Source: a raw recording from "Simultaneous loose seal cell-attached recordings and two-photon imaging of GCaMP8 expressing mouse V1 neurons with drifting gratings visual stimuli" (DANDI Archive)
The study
The authors compare green calcium sensors (jGCaMP8s/m/f, jGCaMP7f, XCaMP-Gf) in layer 2/3 neurons of mouse primary visual cortex, imaging fluorescence while a loose-seal pipette records one neuron's action potentials, to ask how quickly and sensitively each sensor reports spikes.

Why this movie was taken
It is one recording of many, not chosen for its content. A lightly anaesthetised male Bl/6 mouse expresses jGCaMP7f by AAV (synapsin promoter); it brightens as calcium rises in cell bodies and neuropil. Logged depth 107 µm. Top: fluorescence, fixed contrast. Bottom: dF/F of the same field against each pixel's 25th percentile, smoothed, black -8.6%, white +118.1%. The recorded pyramidal neuron is about 45% from the left and 50% from the top of each panel. Two-photon, 122 Hz, 30 raw frames averaged per frame (about 0.25 s), 0 to 59.52 s; 0.413 µm per pixel. Motion-corrected by the authors; bleaching uncorrected. Fast events are blurred. Gratings last 2 s, starting at 1.7 s and every 4 s: 90, 0, 270, 0, 135, 180, 225, 180, 180, 180, 315, 135, 135, 0, 45°. Pipette spikes (approximate counts), s: 0.0 (2), 0.5 (2), 4.9 (3), 5.2 (3), 8.1 (8), 9.5 (3), 16.4-16.8 (10), 20.0 (2), 21.0 (2), 21.9 (2), 25.7 (4), 33.5 (2), 33.9 (2), 37.9, 41.9 (3), 53.8 (2).

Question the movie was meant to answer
Does fluorescence in the recorded neuron, other cell bodies or neuropil change with the spikes or gratings, and if so where and when?

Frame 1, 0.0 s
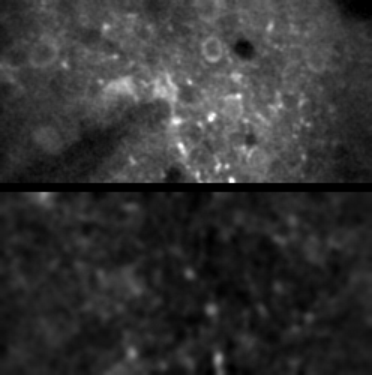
Layer 2/3 neurons of mouse visual cortex lie here among a dense neuropil of dendrites, axons and synapses. Action potentials open voltage-gated calcium channels, and synaptic input can raise calcium locally in dendrites. Calcium binding brightens jGCaMP7f, and fluorescence then falls as pumps and exchangers clear the ion. Several somata are rings because the sensor fills the cytoplasm but is largely kept out of the nucleus; more evenly filled somata may be cut off-centre or have sensor in the nucleus. Bright puncta are probably dendrites or boutons crossing the plane. Round dark gaps are probably vessels or unlabelled cells, and the dark diagonal band ending beside the recorded neuron is probably the pipette, though a vessel is possible. The experiment asks how the neuron's own spikes, and gratings that drive orientation-selective cells, appear as calcium.

No grating has been shown yet, and the network is mostly near baseline: dF/F is low across most somata and neuropil. Calcium is modestly raised in a few isolated puncta, probably individual processes active spontaneously or from input just before the recording. The pipette logs two spikes at about 0.0 s, but the recorded soma shows no distinct rise; sensor lag, averaging or a small response could explain this.

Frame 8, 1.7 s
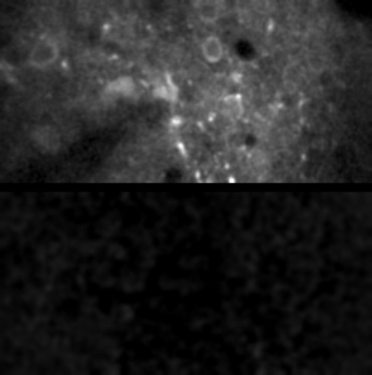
A neuron well away from the pipette fires spontaneously, probably a short burst, before any grating appears. Its soma, beside a small dark gap, brightens by 0.2 s, is brightest around 0.5 s, has largely faded by 1.0 s and is back near baseline by 1.7 s. A quick rise followed by a fall over several hundred milliseconds fits calcium entering through voltage-gated channels and then being cleared.

Meanwhile the puncta active at the start and the weak diffuse neuropil signal decline together, leaving dF/F low almost everywhere. The surrounding circuit was probably settling after a spell of shared spontaneous activity, common under light anaesthesia, although early bleaching or a small focus shift could add to field-wide dimming.

The recorded neuron fires two more spikes at about 0.5 s, yet its soma again shows no distinct rise, so small spike pairs may be hard to see here. The first grating (90°) is only starting, too early to judge a visual response.

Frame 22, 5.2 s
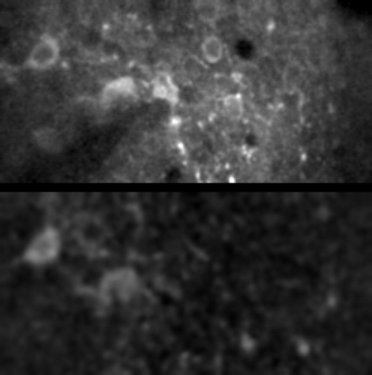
A burst of shared spontaneous activity sweeps part of the network in the blank period, beginning a little over 1 s after the 90° grating ended. During that grating, somata and neuropil stay near baseline, so any response here is too small to see.

At 4.7 s only a thin process is faintly raised. The recorded neuron is the first soma to join visibly: with its first spike triplet it rises by about 20% at 4.9 s, while the field around it is still near baseline. By 5.2 s a distant pyramidal-shaped soma and the soma beside the pipette have both brightened, the latter together with a process leaving it, which fits spikes letting calcium into soma and proximal dendrite. Fainter somata, scattered puncta and the diffuse neuropil rise as well. Such near-synchrony probably reflects a shared synaptic drive, like the up states known under light anaesthesia.

The rise at 4.9 s is the recorded neuron's first visible spike-linked calcium signal. It is no higher at 5.2 s, as its second triplet is fired, and stays weaker than its neighbours', perhaps because its baseline is bright or because calcium from the new spikes is still to be reported.

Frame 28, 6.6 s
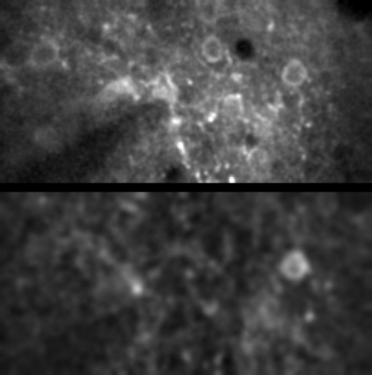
The shared spontaneous burst winds down, and a different part of the network becomes active during the second grating (0°, from 5.7 s). The recorded neuron's soma brightens clearly at 5.4 s, just after its second triplet, then largely fades by 5.7 s, so calcium from the closely spaced triplets added up and was then cleared. The distant pyramidal-shaped soma fades more slowly: it peaks at 5.4 s and is still about a third of its peak at 6.4 s, perhaps because it fired longer or loaded more calcium. The soma beside the pipette and the punctum next to it stay raised into the grating, so they may be receiving fresh drive.

From about 5.9 s, neuropil gradually brightens, probably as visual input activates axons and dendrites, and the structure beside the small dark gap rises modestly at the same time. A previously dim soma away from the pipette shows a faint ring at 6.4 s and brightens sharply by 6.6 s, which fits a spike burst in a cell that may prefer this orientation. One trial cannot exclude spontaneous firing; the 0° repeats at 13.7 and 53.7 s can test it. The recorded neuron logs no spikes during this grating so far, and its soma does not exceed the surrounding neuropil.

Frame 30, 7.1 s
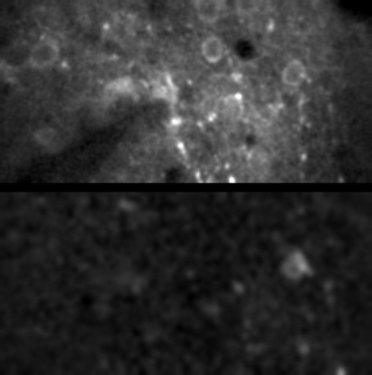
The responding soma away from the pipette reaches its calcium peak and starts to clear while the 0° grating is still on. Its cytoplasmic ring is brightest at 6.9 s, then dims clearly by 7.1 s, staying brighter on one side where a short process seems to leave. This fits a brief burst that has slowed or stopped, with extrusion now outpacing calcium entry, rather than firing sustained until the grating ends at 7.7 s.

The neuropil near it fades even sooner, falling from 6.6 s to near baseline by 7.1 s. That weakens the idea of steady visual drive: the input may have been transient or adapting, or part of a spontaneous event. Slightly different structures come into view at 7.1 s, so a small focus shift may exaggerate the dimming and account for some newly bright puncta.

The process beside the pipette also dims. The recorded neuron logs no spikes, and its soma stays near baseline, as expected.

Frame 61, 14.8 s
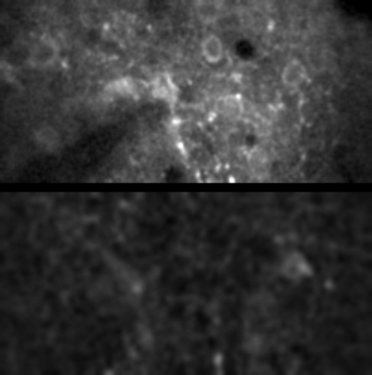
The recorded neuron gives its clearest spike-linked calcium signal so far. Its soma rises at 8.1 s with a burst of about eight spikes and reaches the top of the dF/F scale at 8.4 s; closely spaced spikes add calcium faster than it is cleared, and the sensor's cooperative binding probably amplifies the sum. It has fallen to about 15% when three more spikes at 9.5 s lift it again, to about 45% at 9.6 s, so even a triplet shows clearly here. It then sinks into the neuropil by about 10.8 s. The first burst falls in the blank, so it may be spontaneous or an offset response. The compact structure beside the small dark gap, which fired before the first grating, leads it, brightening at 7.9 s, just after the 0° grating ends; most neighbours stay quiet.

That structure is bright again at 10.1 s, about 0.4 s into the 270° grating, as neuropil rises diffusely from about 3 to 11%. The neuropil stays raised through most of the grating and is near baseline by 12.0 s. Onset-timed rises in both favour visual drive.

From 14.0 s, 0.3 s into the repeated 0° grating, the soma that answered the first one shows a bright ring again, weaker than before up to 14.8 s. This supports 0° tuning, though two trials remain thin evidence. A punctum and thin slanting process beside the pipette also brighten from 14.3 s.

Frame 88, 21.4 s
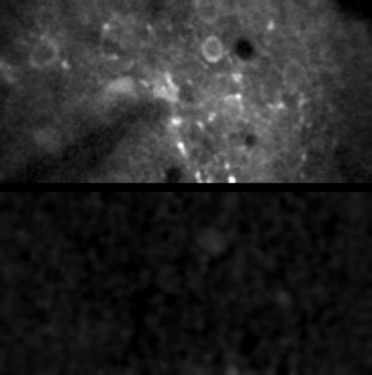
The recorded neuron fires another burst strong enough to show clearly as calcium. With about ten spikes at 16.4-16.8 s, its soma reaches the top of the dF/F scale at 16.5 s together with thin processes leaving it, probably its proximal dendrites loaded by the same spikes; it has dropped by half by 17.0 s and is near baseline by 18.2 s. Like the 8.1 s burst, this one falls in a blank about 0.7 s or less after a 0° grating, so spontaneous drive or an offset response both remain possible.

Before that, the 0° soma peaks at 15.0 s and fades by about 16.2 s. The compact structure beside the small dark gap brightens at 15.7 s, just as the grating ends, as it did after the first 0° grating. An elongated process and a bright punctum then flash together at 16.0-16.5 s.

During the 135° grating, activity is near baseline. As it ends, at 19.7 s, the ring-shaped soma next to the larger dark gap jumps to near the top of the scale, and it is already fading when the same elongated process and punctum flash again at 20.2 s. Because that pair also fired without this soma at 16.0 s, they probably belong to one neurite of another cell.

The recorded neuron's spike pair at 20.0 s leaves no distinct rise; the pair at 21.0 s coincides with a faint one, about 8% above the surround, at 21.2 s.

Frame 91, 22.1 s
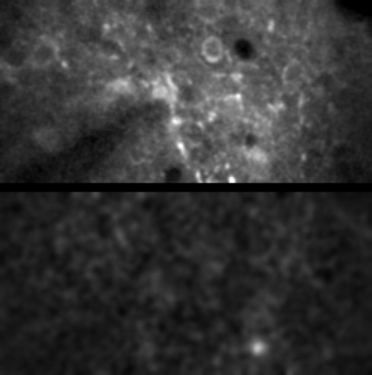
A new wave of calcium begins as the 180° grating comes on at 21.7 s. The compact soma or dendrite beside the small dark gap starts to rise at 21.9 s and is clearly bright by 22.1 s, while weaker dF/F spreads through the neuropil. That delay fits visual input driving spikes in this cell and activity in many axons and dendrites. But the same structure was active in earlier blanks, so coincident spontaneous firing remains possible until the later 180° trials. The broad rise could also include a slight focus shift, since some other somata now look sharper without a matching strong dF/F rise.

Just before onset, a punctum far from the pipette flashes at 21.6 s and largely fades by 21.9 s, probably a process active on its own. The ring-shaped soma's residual calcium also clears.

The recorded neuron fires about two spikes at 21.9 s. Its soma brightens only faintly, but at 21.9 s it leads the surrounding neuropil and stays about 10% above it at 22.1 s, so a small calcium rise from this spike pair is likely.

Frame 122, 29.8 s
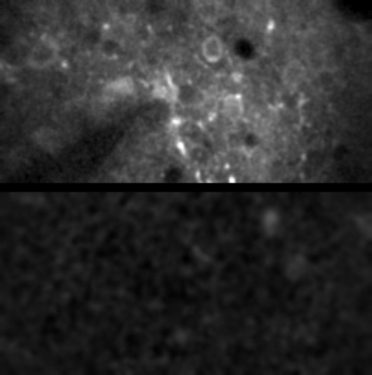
One neuron away from the pipette dominates this interval, firing during both the 180° grating and, more strongly, the 225° grating. Its soma rises from 23.1 s, more than 1 s into the 180° grating, peaks at 23.6 s and is faint in the blank at 24.6 s. It rises again at 26.1 s, within 0.4 s of the 225° onset, and is saturated through much of the grating until 27.8 s, which suggests sustained spiking with calcium entry outpacing clearance; by 29.8 s only a trace remains. This is probably the soma that answered both 0° gratings. Since 0° and 180° share an orientation, it may be orientation-selective but broadly tuned, which one 225° trial cannot settle.

A distant punctum flashes at 22.6 s. The structure beside the small dark gap has largely faded by 23.4 s, so its activity did not last through the 180° grating.

In the blank, a second shared spontaneous event passes through: the distant pyramidal-shaped soma fires at 25.1 s with a process leaving it, followed at 25.3 s by a soma at the field edge, thin branching processes and the elongated process with its punctum.

The recorded neuron's roughly four spikes at 25.7 s lift its soma distinctly, to about 35%, at 25.8 s, before neuropil rises; it is back among the neuropil by 26.6 s. A punctum is active at 29.8 s, as the second 180° grating is just starting, too soon to call it visual.

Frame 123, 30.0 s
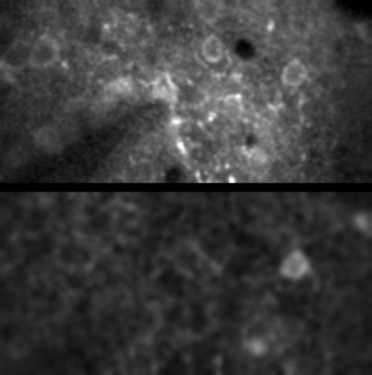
Two neurons switch on together about 0.3 s after the second 180° grating begins (29.7 s). The ring-shaped soma away from the pipette, probably the cell that answered the 0°, first 180° and 225° gratings, goes from a faint trace to a bright cytoplasmic ring within one frame, as expected if a spike burst opens its calcium channels. The trace had been level for about half a second before this, so it was probably leftover calcium from the 225° response rather than the start of the new one.

The structure beside the small dark gap also brightens, repeating its early response to the first 180° grating. That strengthens the case for visual drive in both cells, though shared spontaneous input remains possible.

Another structure at the field edge brightens, while the punctum active at 29.8 s has faded. Neuropil rises across the field, from about 3 to 13%, along with a thin process; a slight focus shift may contribute, since other somata sharpen too. The recorded neuron logs no spikes, and its soma shows no distinct rise.

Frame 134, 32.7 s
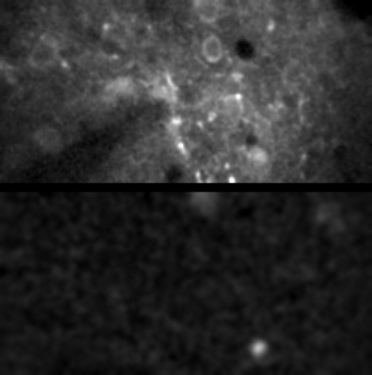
The ring-shaped soma away from the pipette finishes its response to the second 180° grating. Its calcium peaks around 30.5 s, then falls to about a third of that by 31.7 s, as the grating ends, so firing probably slowed and clearance took over while the stimulus was still on. This early peak resembles its first 0° response.

The compact structure beside the small dark gap, probably an off-centre soma, behaves oppositely. It holds a moderate level, climbs late in the grating to near the top of the scale at 31.2 s, dips, then saturates in the blank at 32.0-32.2 s, so it was firing before the grating ended. At 32.2 s other cells join it: a soma at the field edge jumps to near the top of the scale, while neuropil and long thin processes brighten, probably dendrites or axons. This fits shared burst firing, either spontaneous or an offset response in cells already excited; the blank after the third 180° grating can help test this. By 32.7 s only the compact structure remains clearly raised.

The recorded neuron logs no spikes and its soma shows no distinct rise, so the event recruits only part of the network.

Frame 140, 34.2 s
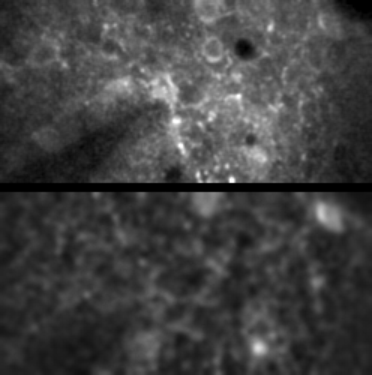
The network falls quiet, then a broad calcium wave starts as the third 180° grating comes on at 33.7 s. The compact structure beside the small dark gap clears its burst calcium over about 1.5 s, fading to a trace by 33.7 s, while two other small processes flash briefly at 33.0 and 33.4 s.

By 33.9 s, a soma at the field edge and the compact structure brighten and neuropil rises faintly. By 34.2 s, a second soma near the edge is bright and many fine processes are raised. This order fits visual input recruiting axons, dendrites and some somata. The compact structure has now risen soon after all three 180° onsets, strengthening the case for visual drive. A slight focus shift could add to the widespread rise. The ring-shaped soma next to the larger round dark gap does not stand out from neuropil, so recruitment is selective.

The recorded neuron's spike pairs at 33.5 and 33.9 s accompany only a small excess over the surrounding neuropil, about 7% at 33.9-34.2 s, without a clear soma outline, so a spike-linked rise is possible but not secure.

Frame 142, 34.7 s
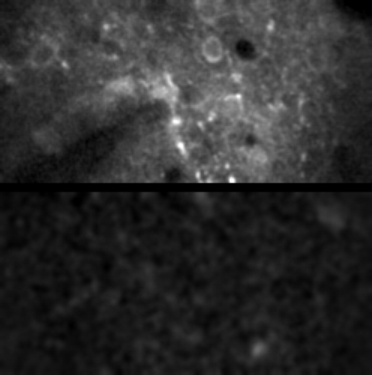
The wave of calcium that began at the onset of the third 180° grating collapses within about half a second, with the grating still on until 35.7 s. Neuropil and fine processes dim sharply by 34.4 s and are near baseline by 34.7 s. Of the two edge somata, the dimmer has mostly faded by 34.4 s, while the brighter is still moderate then and only a faint trace at 34.7 s. The compact structure beside the small dark gap also declines, but remains the most raised. Firing has therefore probably slowed or stopped, leaving clearance to dominate, as in the earlier transient responses to gratings. Adaptation or inhibition could cut the drive short, or the wave may have been a brief spontaneous event that happened to coincide with grating onset.

A small focus shift may exaggerate the drop. The soma beyond the larger dark gap, which fired early in the second 180° trial, never rises above the surrounding neuropil here, so the same stimulus does not reliably make it spike. The recorded neuron logs no spikes and its soma sinks back with the neuropil.

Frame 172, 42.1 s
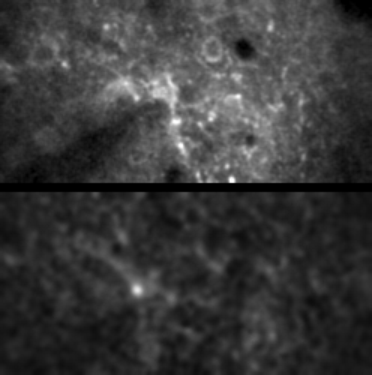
The network falls quiet after the third 180° grating, then visual drive probably recruits it again with the fourth (37.7 s). The compact structure beside the small dark gap brightens once more within the third grating, at 34.9 s, and slightly at 36.4 s, then gives its fourth 180° response: it rises by 37.9 s, is bright at 38.1 s and is declining by 38.4 s as neuropil rises modestly. The soma beyond the larger dark gap, the originally dim 0° responder, starts faintly and becomes a bright ring near the top of the dF/F scale from 39.1 to 39.6 s, late in the grating. By 40.8 s, in the blank, only a trace remains, so its burst had probably ended and clearance dominated.

At 41.3-41.6 s, just before the 315° grating, the distant pyramidal-shaped soma and the soma beside the pipette rise together as they did at 5.2 s, probably another shared spontaneous event. At 42.1 s, 0.4 s into the grating, the punctum and slanting process beside the pipette brighten sharply, probably a dendrite receiving input or carrying spikes; they were also active in the first two 0° gratings. The recorded neuron's three spikes at 41.9 s accompany a weak rise that barely exceeds the surrounding neuropil.

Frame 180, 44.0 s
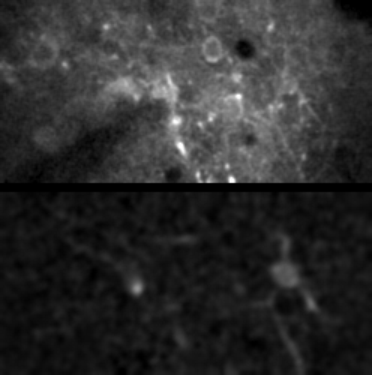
A pyramidal-looking neuron far from the pipette probably fires a burst just after the 315° grating ends at 43.7 s. Its soma and several thin processes, indistinct at 43.8 s, are all raised by 44.0 s. Its centre lies about 4 µm from that of the 0° responder, so it is probably a different cell partly above or below that one. Two processes appear to leave the soma and others skirt the dark gap below it, so they are probably its dendrites. Spikes that back-propagate would open calcium channels along soma and dendrites almost together, which averaging shows as simultaneous. An offset response or spontaneous firing could drive this. The surrounding neuropil stays low, so this is not a broad network event.

During the grating, the weak diffuse neuropil signal fades to baseline. The punctum beside the pipette dims, is lost by 42.8 s, then returns from 43.3 s and peaks at 43.8 s with its slanting process, suggesting a second dendritic calcium event, though focus drift could contribute.

The recorded neuron logs no further spikes, and its soma stays near or below the surrounding neuropil, so it takes no visible part in either event.

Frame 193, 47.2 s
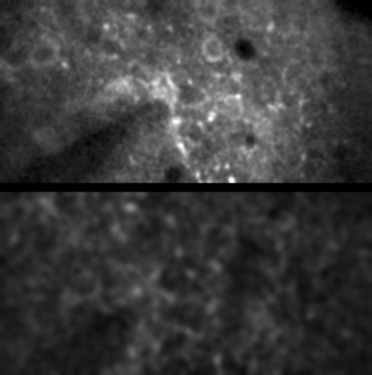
The network falls quiet after the 315° grating, then becomes weakly active again during the 135° grating (from 45.7 s). The pyramidal-looking neuron's soma and dendrites lose nearly all their signal by 44.5 s, fitting a short burst followed by calcium clearance, though a focus shift may speed the apparent loss. By 45.0 s dF/F is low almost everywhere.

At 46.2 s, about 0.5 s into the grating, the punctum beside the pipette and its slanting process light up together again, dim by 46.7 s and partly return at 47.2 s. This repeat supports one dendrite or axon with brief calcium events. It also rose early in the 315° grating, which shares this orientation, but orientation tuning is doubtful: the punctum was active in the first two 0° gratings as well, and stayed dim throughout the first 135° grating.

Neuropil, fine processes and puncta rise diffusely through 47.2 s, to about 13%, probably from visual or shared spontaneous input, although sharper fine structure suggests a focus contribution. Faint branching signal crosses the recorded neuron's region, but it logs no spikes and its soma does not stand out.

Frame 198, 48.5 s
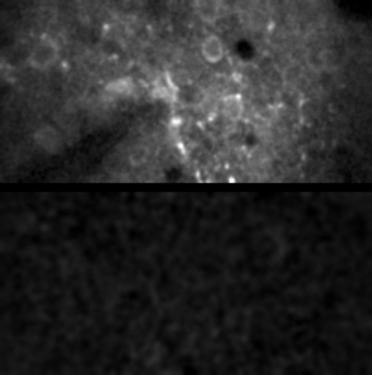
The weak, widespread activity of the 135° trial dies out, leaving the network quiet in the blank. The diffuse neuropil signal drops steeply between 47.2 and 47.5 s, before the grating ends at 47.7 s, so the input to these axons and dendrites had probably already waned, through adaptation or because it was a passing spontaneous event.

A few fine structures outlast it. One punctum between the recorded neuron and the ring-shaped soma brightens slightly at 47.5 s, and another just beside the recorded neuron persists near a faint slanting process. Both fade by 47.7 s, as expected if brief calcium entry into single dendrites or boutons is followed by clearance.

Only weak, patchy neuropil signal remains until 48.2 s, and dF/F is near baseline everywhere by 48.5 s. That last drop may include a focus shift, because a ring-shaped soma beyond the pipette becomes clearer without a dF/F rise. No offset response has appeared. The recorded neuron logs no spikes, and its soma stays at baseline.

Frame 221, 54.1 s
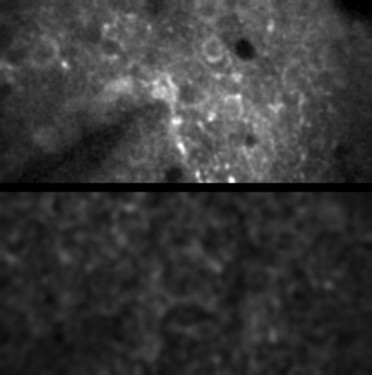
The network stays quiet except for one neurite, weak activity in the next 135° grating (49.7 s) and a broader calcium rise starting with the third 0° grating (53.7 s). The interval's strongest event is in the elongated process and bright punctum near the ring-shaped soma, which flash together at 49.7-49.9 s. They begin as the grating comes on, probably too early for a visual response, and again without the ring-shaped soma, which fits one neurite of another cell. The punctum beside the pipette flickers in the blank at 48.9 s.

At 50.4 s, neuropil rises patchily, and the punctum beside the pipette stands out faintly, as in the previous 135° trial. All are near baseline by 51.2 s, with the grating still on, so any visual input was transient or adapting. No clear offset response follows.

At 54.1 s, dF/F rises across neuropil, fine processes and puncta, as expected if visual input recruits many axons and dendrites; sharper fine structure suggests a focus shift adds to it. The earlier 0° soma does not stand out, but this is early to judge. The recorded neuron's two spikes at 53.8 s coincide with a faint somatic rise at 53.9 s, about 10% above its surround and just ahead of the wider neuropil.

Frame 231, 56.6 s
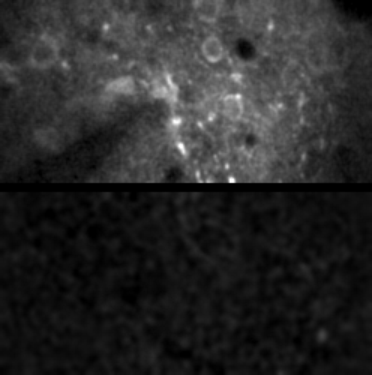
The 0° grating holds the neuropil weakly active for most of its 2 s, and the network then returns to quiet in the blank. Diffuse dF/F stays near 10% from 54.1 to 54.8 s, drops out for a single frame at 55.1 s, returns by 55.3 s, thins through 56.1 s and is near baseline by 56.6 s. The one-frame gap is shared by the whole field and is too brief for calcium clearance and reloading, so it is probably movement. Otherwise this outlasts the brief rises in several earlier trials and fits continued visual input to axons and dendrites, though a focus shift may exaggerate the final drop.

Around 54.6 s a thin branching pattern stands out faintly near the recorded neuron. It logs no new spikes and its soma does not stand out, so these are probably passing dendrites or axons.

The compact structure beside the small dark gap rises from 55.3 s, late in the grating, brightens further at 55.8 s, just after offset, and fades by 56.1 s. It also fired around the ends of both earlier 0° gratings, so an offset response is possible, though here its rise starts too early to be purely that. A distant punctum then flashes, leaving a trace at 56.6 s.

The earlier 0° soma shows no clear response, weakening the case for reliable 0° drive.

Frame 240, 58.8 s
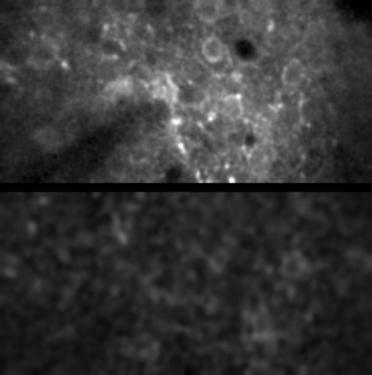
A single process running past the ring-shaped soma near the larger dark gap becomes active in the blank. It brightens along its length at 57.1 s, about 0.6 s before the 45° grating (57.7 s), so this is probably a spontaneous calcium event in one dendrite or axon. The end that was brightest loses most of its signal by 57.3 s, fitting clearance, but the other stretch brightens again from 57.6 to 58.0 s and fades through 58.5 s. That could be a second event in part of the same process; a slow focus shift along an oblique process is the main alternative, and either explains the shift of signal better than a travelling calcium wave.

During the grating, neuropil rises weakly and diffusely from 58.0 s, most noticeably by the small dark gap, probably from visual input. A soma beyond the larger dark gap, probably the earlier 0° responder, shows a faint ring by 58.8 s. Its outline also sharpens in fluorescence, so focus may account for much of this; it is far weaker than its earlier bursts.

The recorded neuron logs no spikes, and its soma does not stand out.

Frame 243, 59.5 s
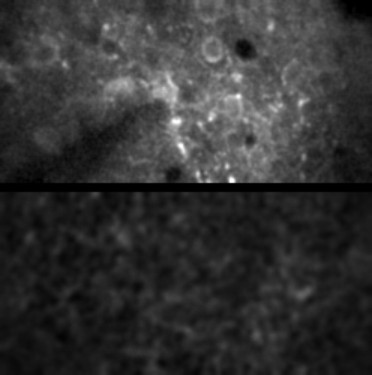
The weak neuropil activity of the 45° grating wavers but does not end with the movie. Diffuse dF/F, including the patch by the small dark gap, thins at 59.0 s and is near baseline at 59.3 s, then returns at 59.5 s to about its earlier level, with the grating still on until 59.7 s, so the drive to these axons and dendrites probably continues. The faint ring of the soma beyond the larger dark gap fades and partly returns over the same frames without a burst-like rise. Its outline also becomes less complete as a distant soma's ring sharpens, so a focus shift probably explains much of its change, and this is no good evidence of a 45° response.

At 59.5 s a short process near that soma brightens slightly in both fluorescence and dF/F, either a small local calcium event or the process drifting into focus.

The recorded neuron stays silent and its soma stays with the neuropil. Across the recording, its largest calcium rises came with its two bursts of roughly eight and ten spikes, both in blanks; three or four spikes at 5.2, 9.5 and 25.7 s gave clear smaller rises, and some spike pairs only faint ones. No consistent grating response appeared in its soma.

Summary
Spikes open voltage-gated calcium channels and synaptic input can also admit calcium; jGCaMP7f brightens, then dims as calcium is cleared. Calcium here came in brief, selective episodes on top of a neuropil signal that rose with most gratings. Shared spontaneous events recruited several somata and processes at 4.9-5.4 and 25.1-25.3 s, and weakly at 41.3-41.6 s. The recorded neuron's soma rose strongly with its large bursts, at 8.4 and 16.5 s, and moderately at 5.4, 9.6 and 25.8 s.

A soma beyond the larger dark gap brightened in gratings at 6.6-6.9, 14.0-15.2, 23.1-23.6, 26.1-27.8, 30.0-30.5 and 39.1-39.6 s. A compact structure beside the small dark gap, probably a soma cut off-centre, rose soon after all four 180° onsets and the 270° onset, and also burst in blanks. The ring-shaped soma beside the larger gap fired once, as the first 135° grating ended (19.7 s). An elongated process and a punctum flashed together four times (16.2, 20.2, 25.3, 49.9 s), probably as one neurite. After 42 s, activity was mostly weak neuropil and single processes, apart from a pyramidal-looking neuron's burst at 44.0 s.

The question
Largely yes. The recorded soma's fluorescence follows its spikes: about six by 5.4 s, eight by 8.4 s, three by 9.6 s, ten by 16.5 s and four by 25.8 s all show clearly. Pairs at 21.0, 21.9 and 53.8 s left faint rises of about 8-10% above the surround; those at 0.0 and 20.0 s left none, and 33.5-33.9 and 41.9 s (three spikes) are uncertain. Missing many spike pairs is usual in population imaging with GCaMP6 [PMC8060029]. The soma showed no consistent grating response.

Neuropil rose within about 0.2-0.5 s of most grating onsets, by about 6% on average, far more consistently than random timing would give; the 90° and first 135° gratings were exceptions. Other cell bodies changed during gratings, notably the soma beyond the larger gap (0°, 180°, 225°) and the compact structure (22.1, 30.0, 34.2, 38.1 s for 180°; 10.1 s for 270°). Both favour vision, but few repeats and spontaneous bursts leave their tuning uncertain.

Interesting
1. The compact structure responds early to 180° and 270°, yet also fires around the end of all three 0° gratings (7.9, 15.7, 55.3-55.8 s) and after the second 180° one (32.0 s). It could have both onset and offset drive. Confidence is moderate for onset, low for offset: two of these rises began before the grating ended, and offsets overall are no better than chance. Many randomised repeats with blank trials and varied grating durations would test this.

2. The soma beyond the larger gap answers identical gratings unevenly: late in the first and fourth 180° trials, early in the second, absent in the third, and not clearly in the third 0° trial. Brain state or adaptation could gate its spiking. The variability is fairly secure, the cause uncertain. Recording LFP or membrane potential alongside repeated gratings, with focus tracked, would separate these.

3. A punctum and slanting process beside the pipette light up together at 42.1, 43.8 and 46.2 s, and earlier in the first two 0° gratings, mostly without a recorded-soma rise. The punctum did brighten with the recorded burst at 8.1 s but not with the one at 16.5 s, so it probably belongs to another cell. Its calcium events may be local, but it shows no stable orientation preference, being dim in the first 135° grating. Confidence is low. Fast volumetric imaging with sparse labelling would trace its parent cell.

